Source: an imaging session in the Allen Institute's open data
# A few dozen cells answer eight overlearned pictures strongly, and the eye helps choose which

This mouse had seen the same eight photographs in 65 earlier sessions. On this day it gave up working for water within five minutes and spent most of the hour running and resting while the pictures went on flashing. That left a long view of how the upper layers of visual cortex treat a thoroughly familiar scene that the animal no longer works for.

Most of the cells barely responded. Of 363 excitatory neurons, 32 answered a picture strongly, and 13 of those fired when their picture vanished. Four of the five busiest cells belonged to another group, which preferred an empty screen. Even the small set of cells answering a picture was not fixed: one flick of the eye could silence one cell and hand the same picture to another. About half of what looks like a code drifting over the hour was a change in where the mouse was looking.

## The circuit and the experiment

Primary visual cortex is the first cortical stage of vision. The excitatory neurons of its layer 2/3 combine input from layer 4, from their neighbours and from higher areas, and send the result onward. Each answers to a particular pattern in a small patch of the retina, its receptive field, and local inhibitory cells keep most of them quiet most of the time.

The cells here lay in one plane, 175 micrometres deep, in a male mouse nearly seven months old. They made GCaMP6s, a protein that brightens when a neuron fires and, in this recording, faded with a time constant of about 1.4 seconds. Responses are given as percentage changes in brightness, after removing the glow of the neuropil, the mesh of axons and dendrites around each cell. Firing is inferred from how fast new brightness was added.

The mouse stood head-fixed on a freely turning disc. A picture appeared for a quarter of a second, followed by half a second of grey, and repeated until it changed to another. A lick just after a change earned water. There were 4,613 flashes and 327 changes, and another 190 flashes were left out without warning. Five minutes of grey came before and after this hour, and the session closed with ten showings of a 30-second film.

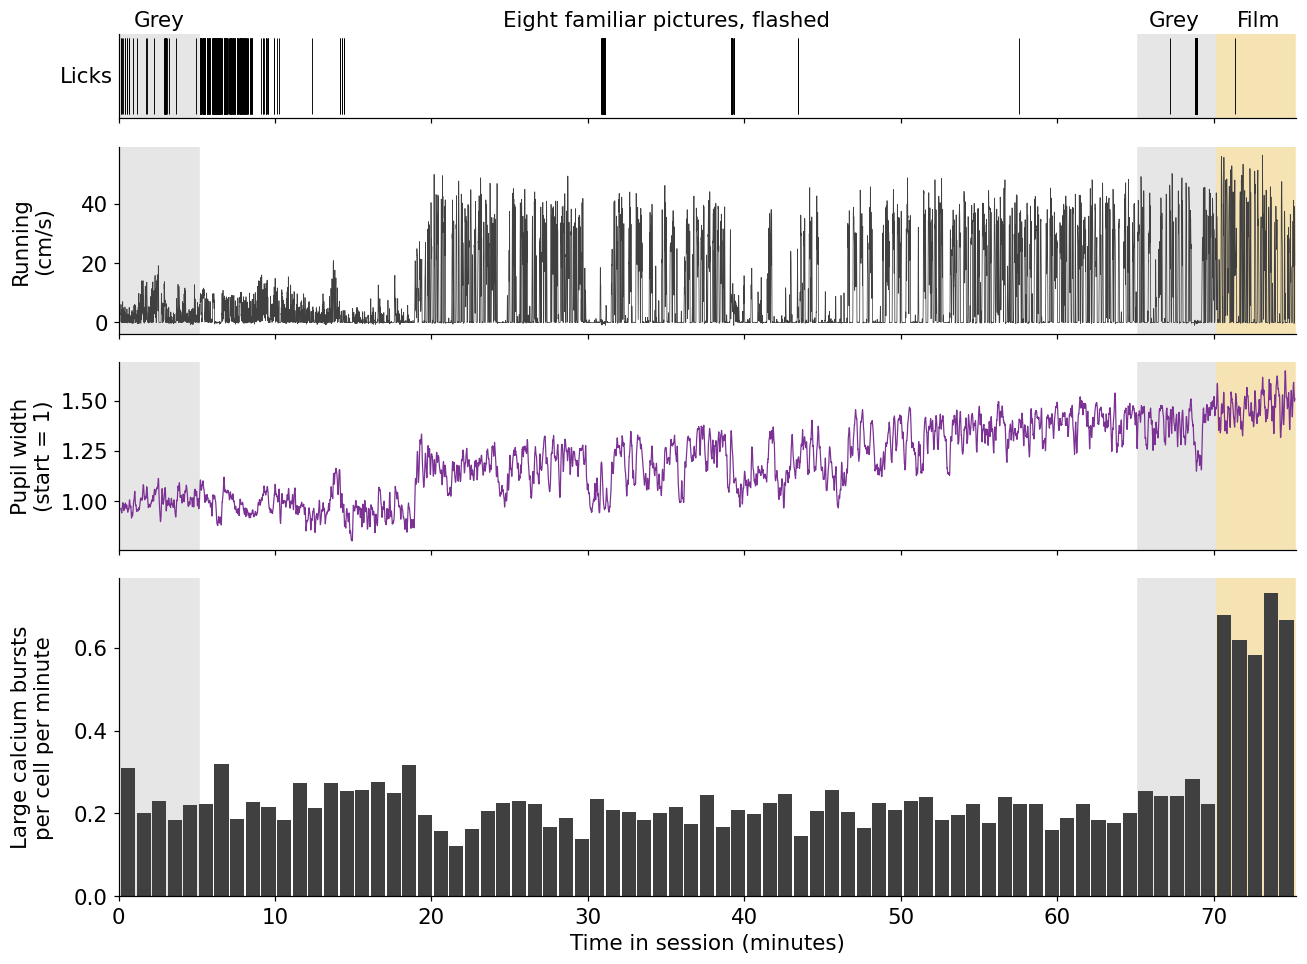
The mouse made 400 of its 501 task licks in the first five minutes, many of them too early, and earned just one reward beyond five free ones. After that it answered one of 313 changes. It was not drowsy. Fourteen minutes into the task it began sprinting in bouts, at around 28 cm/s, and its pupil ended the hour about 40% wider than it had been before the sprinting began. All measurements below come from this one mouse on this one day.

## 1. The pictures raise no more bursts than a grey screen

The average cell produced 0.21 large calcium bursts per minute during the pictures, counting rises of at least 20% that stood well clear of noise. On plain grey it produced 0.23 before the task and 0.25 after it. Half the cells, 181, had fewer than six such bursts in the whole hour.

Setting aside the blank-screen cells described below, only 32 cells, or 9%, were strongly driven by a picture, holding a brightness at least 5% above baseline while it repeated. They were very selective. For the median cell, the second-best picture drew 18% of the response to the best. Each picture had only a handful of such cells in the field. Yet from these 32 alone, a classifier named the picture on 83% of single flashes that it had not been trained on, where chance is 12.5%. All 363 cells raised this to 88%.

The pictures also left a faint but widespread trace. The roughly 320 cells with no sizeable response together managed 63%. Some of that may be leftover glow, since the neuropil alone managed 74%.

The quiet cells were capable of much more. When the film began, bursts tripled to 0.66 per minute. On held-out showings, 156 cells exceeded 5% at their preferred moment of the film, against about 27 expected by chance. They included 87 of the 181 near-silent cells. Running does not explain the jump, which appeared both at rest (0.18 to 0.42) and on the move (0.24 to 0.78).

Other work with this task found that familiar pictures recruit fewer excitatory cells than new ones (Garrett and colleagues, eLife, 2020), so long training may contribute to the silence. But the film also moves and offers far more patterns for a narrowly tuned cell to match. This session cannot separate those causes.

## 2. Some cells report a picture's arrival, and others its departure

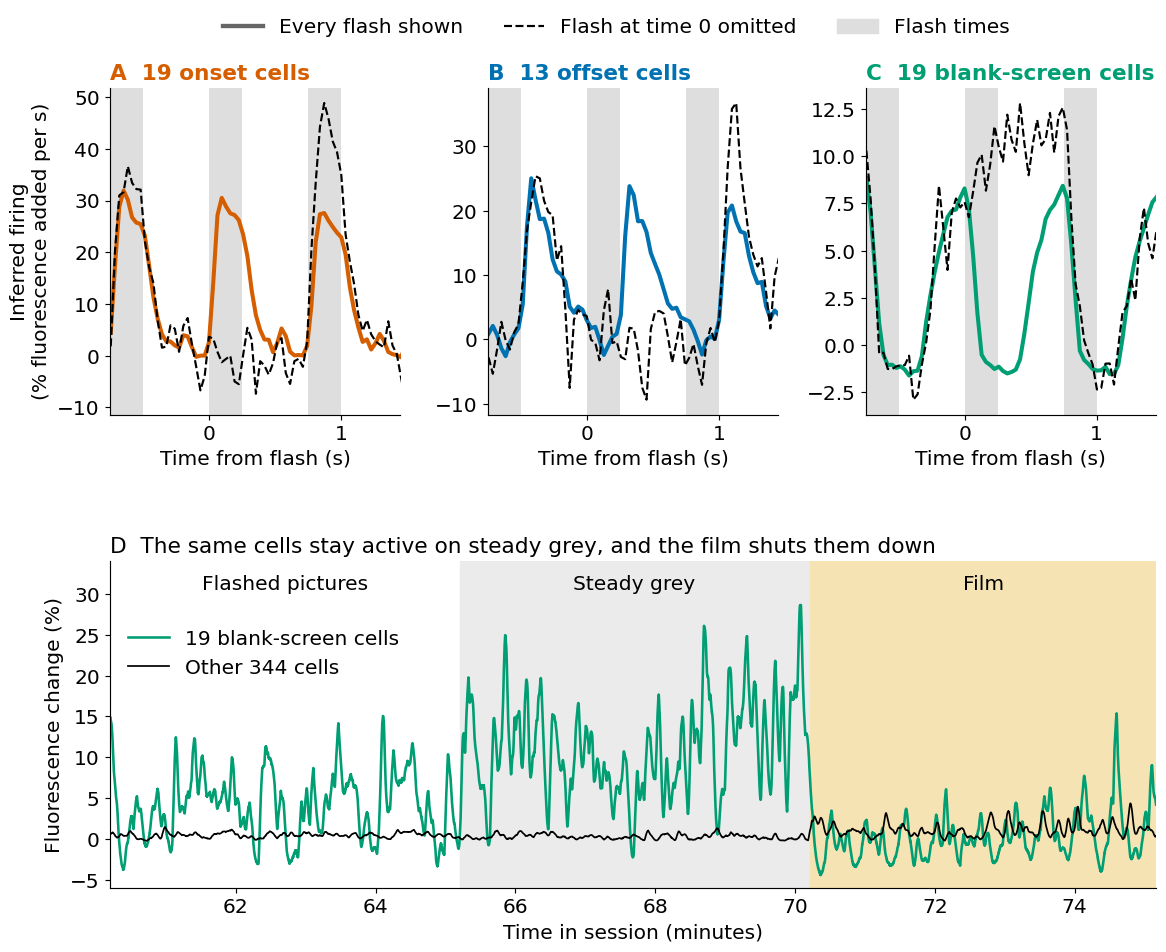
The 32 picture cells fell into two groups with almost nothing between them (panels A and B, each cell shown for its best picture). Nineteen onset cells began firing a median of 65 milliseconds after their picture appeared. Thirteen offset cells stayed nearly silent while it was on the screen and began about 70 milliseconds after it disappeared. The same timing held in separate halves of the data for 31 of the 32 cells, and for all of them without any neuropil correction.

A cell that fires between flashes might be anticipating the next one. The omitted flashes rule that out for the offset cells. When a picture failed to appear, their response in the following gap failed too. They also responded after the very first flash of a newly changed picture, whose identity the mouse could not have predicted. The grey gap therefore holds an active, picture-specific report of what has just gone.

Both groups adapted only modestly. The first flash of a new picture drove onset cells 1.6 times as strongly as later repeats, and offset cells 1.2 times. The loss was complete by the second flash, and responses then held level through at least the tenth. Skipping one flash raised the next response 1.4-fold in both groups.

The simplest mechanism for the offset response lies in the receptive field. When a dark patch returns to grey, that spot brightens, so removing a picture is locally like showing its negative. A cell suited to the negative will fire at that moment. Rebound from inhibition could do the same, and the recording does not distinguish the two.

## 3. The busiest cells prefer a blank screen

Nineteen other cells, 5% of the population, brightened when a flash was omitted, by 4% on average. The rise was nearly as large when cells were picked on half the omissions and measured on the rest. This small group produced between a third and a half of all activity during the task, depending on the measure, with a few very active members supplying most of it.

It is tempting to call them surprise detectors, but their behaviour at other times suggests something plainer (panels C and D above). An ordinary flash shut them down within about a tenth of a second. On average they recovered about a quarter of a second after it ended and fired until the next flash stopped them. An omission simply left them running. Recovery depended on the picture, however: one of the busiest averaged about 50% above baseline while one picture repeated and was almost silent with two others.

When the task ended and the screen stayed grey for five minutes, they stayed active, averaging 11% above baseline. The film brought them down to 0.4%, while the average of all other cells rose from 0.3% to 1.1%. Late in the session, the group's firing during an omission was about the same as on steady grey, when no picture was due.

Two observations qualify this. Averaged over the whole hour, firing during an omission ran a quarter to a half higher than at the end of a normal gap, which could be continued recovery or a small signal of expectation. And four of the 19 were more active during the film than on grey.

Neurons suppressed by contrast have long been known in the visual system. In mouse cortex the behaviour is typical of VIP cells, a class of inhibitory neuron (Millman and colleagues, eLife, 2020). In this task VIP cells ramp up between familiar pictures and through omissions, while such ramps are rare in excitatory cells (Garrett and colleagues). Here the excitatory cells that did it were rare too, but they took a large share of the activity. My guess is that they receive steady excitation which patterns override by recruiting inhibition, some for longer than others.

## 4. Eye position helps decide which cells answer a picture

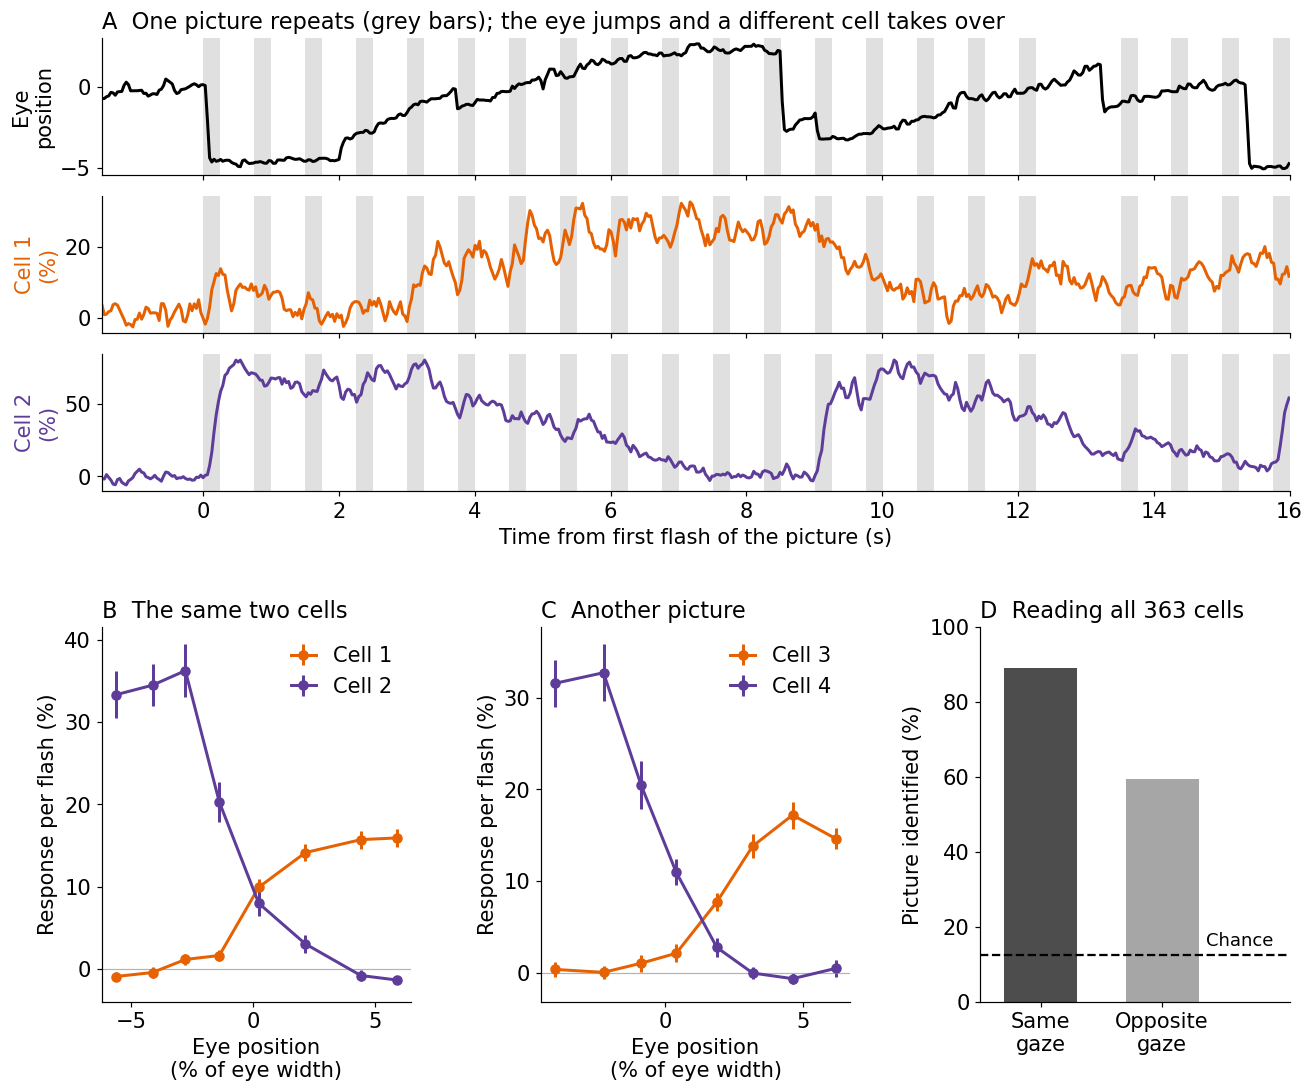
This mouse's eye moved in a sawtooth. It slid slowly one way, two to three times as fast during running as at rest, and then jumped back. Of 654 large jumps, or saccades, 91% went in the same direction. Pooled across hundreds of sessions in other head-fixed mice, saccades were split almost evenly between the two horizontal directions and averaged about 7 degrees (King and colleagues, eNeuro, 2023), so this mouse may be atypical. Its pupil ranged over about 11% of the width of the eye.

That was enough to exchange one cell for another. In the clearest case, two cells preferred the same picture (panels A and B). With the eye toward one end of its range, one gave 33% per flash and the other nothing. Toward the opposite end, the former gave nothing and the latter 16%. Seven times a saccade jumped from one cell's side to the other's while the picture was repeating, and each time the silent cell's response rose on the very next flash. A second pair traded another picture in the same way (panel C), after eight of eight such saccades.

Gaze goes along with running and arousal, but both exchanges persisted when the mouse stood still. In the first pair, eye position predicted 43% and 65% of the flash-to-flash variance in held-out data, whereas running predicted 7% and 22%. After allowing for running, pupil size, elapsed time and brain movement, gaze still mattered in 28 of the 32 picture cells. Its effect was large, over a tenth of the variance, in about a third. The two most strongly driven cells were nearly indifferent to it.

A classifier trained on all cells at one end of the eye's range named 89% of flashes at that end and 59% at the other, still far above chance (panel D). With just the picture cells and a stationary mouse, the drop was from 81% to 56%.

Because the eye's average position shifted once the mouse began sprinting, the code appeared to drift. One cell's response fell from 27% early in the task to 7% in the last quarter of an hour. Yet on the 23 late flashes when the eye was back in its old place, the cell gave 37%. Likewise, a classifier trained on the picture cells in the first 14 minutes scored 74% then, and still 74% in the second half of the hour at the same gaze. At the opposite gaze it scored 63%. Matching gaze halved the picture cells' average change between those periods, though a few grew severalfold stronger regardless.

The likely mechanism needs no plasticity. Receptive fields are fixed to the retina, so turning the eye slides each onto a different part of the photograph. When only a handful of cells in a patch of cortex respond strongly, a small slide replaces a good share of them. Receptive fields were not mapped here, so a direct signal of eye position remains possible.

## 5. Apparent partners and rivals often just share an eye

With the average response to each picture set aside, the cells shared little beyond the glow around them. The mean correlation between pairs was 0.01. It was about 0.2 when most of the neuropil glow was left in, and since removing the glow also removes some real shared activity, the truth probably lies between.

A few pairs stood out. The two cells that traded a picture had a correlation of −0.50 during that picture, as though each inhibited the other. Allowing for eye position reduced it to −0.05. Across 58 pairs that preferred the same picture, allowing for gaze, running and pupil halved the spread of correlations.

Several partnerships partly survived. The strongest joined two widely separated offset cells, which had a correlation of 0.62 and kept 0.51 after those allowances. They may share input, or may simply register eye position more finely than the camera did.

The blank-screen cells did not act as a team, with a mean correlation of about 0.01. One was active almost only at rest and another almost only during running. They may share the signal that silences them while drawing their excitation from different sources.

## 6. Running amplifies vision, with little advance warning

At matched eye positions, 26 of the 32 picture cells responded more strongly during running, by a median factor of 1.7. The whole population identified 98% of flashes during running and 81% at rest. Gaze could hide this gain entirely. One cell responded about equally in the two states overall, yet nearly three times as strongly during running at matched gaze, because running tended to carry the eye out of its preferred zone.

The start of a sprint brightened the neuropil by 2.9% while pictures were flashing. On steady grey the rise was only 0.5%, indistinguishable from zero over the 16 starts available. In other mice, running boosted excitatory cells far less in darkness than during visual stimulation, but there a grey screen served almost as well as a pattern (Pakan and colleagues, eLife, 2016). The weak effect on grey here is therefore unexpected, and rests on few starts.

The population barely announced a sprint. Activity in the second before about 150 starts was hard to tell from equally long pauses that continued. It scored about 0.6 on a scale where 0.5 is chance, at the edge of what shuffled data reached, compared with about 0.9 just after the start. One very active cell built up during pauses whether or not a run followed, though it stood higher before those that ended in one. The layer seems to learn of movement mostly as it happens.

## 7. The mouse stopped licking but still noticed

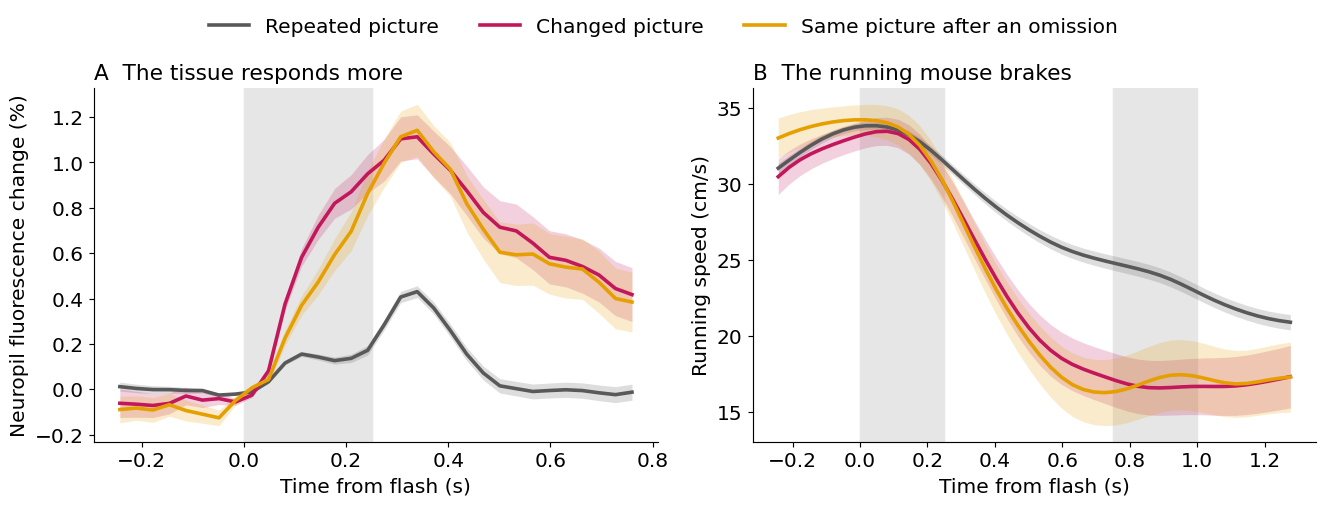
The cortex went on registering the changes that the mouse let pass. The population identified the new picture on 91% of them. The neuropil brightened by 1.1% for a change, against 0.4% for a repeat.

The legs responded too. When a change caught the mouse running faster than 20 cm/s, it dropped below 10 cm/s before the next flash in 29 of 67 cases, or 43%. After ordinary repeats it did so in 22%. The extra slowing emerged about 0.3 seconds after the picture appeared, and it held after allowing for speed and for how long the mouse had been running. The mouse licked on only one of those 67 changes.

An omission did not itself cause braking (14%). But the return of the same picture after an omission did, in 23 of 47 cases, or 49%. That flash also brightened the neuropil by 1.1%, as much as a real change did, though more slowly.

Neuropil and legs thus both treated an old picture after a longer gap much like a new picture. A reasonable guess is that braking is a leftover of the trained stop-and-lick response, triggered by any flash that escapes adaptation. The evidence from single flashes is mixed. Changes followed by braking drew twice the early neuropil response of those that were not, but no such link held after omissions or repeats.

## 8. A last group appeared when the film ended

Imaging continued for about 23 seconds after the film. The pupil widened by a quarter, which suggests that the screen went dark, although this was not recorded. Thirteen cells then averaged more than 10% above baseline. The film often recruited as many, but most of these had never been so bright for so long. One of the blank-screen cells held about 200% for 20 seconds, three times its best 20 seconds of the task. Another cell, which had not produced one large burst in the hour of pictures, averaged 60%.

This happened once, and its cause is a guess: these cells may signal dimming or darkness. Together with the film, it suggests that much of this layer was quiet because the pictures never showed what those cells respond to.

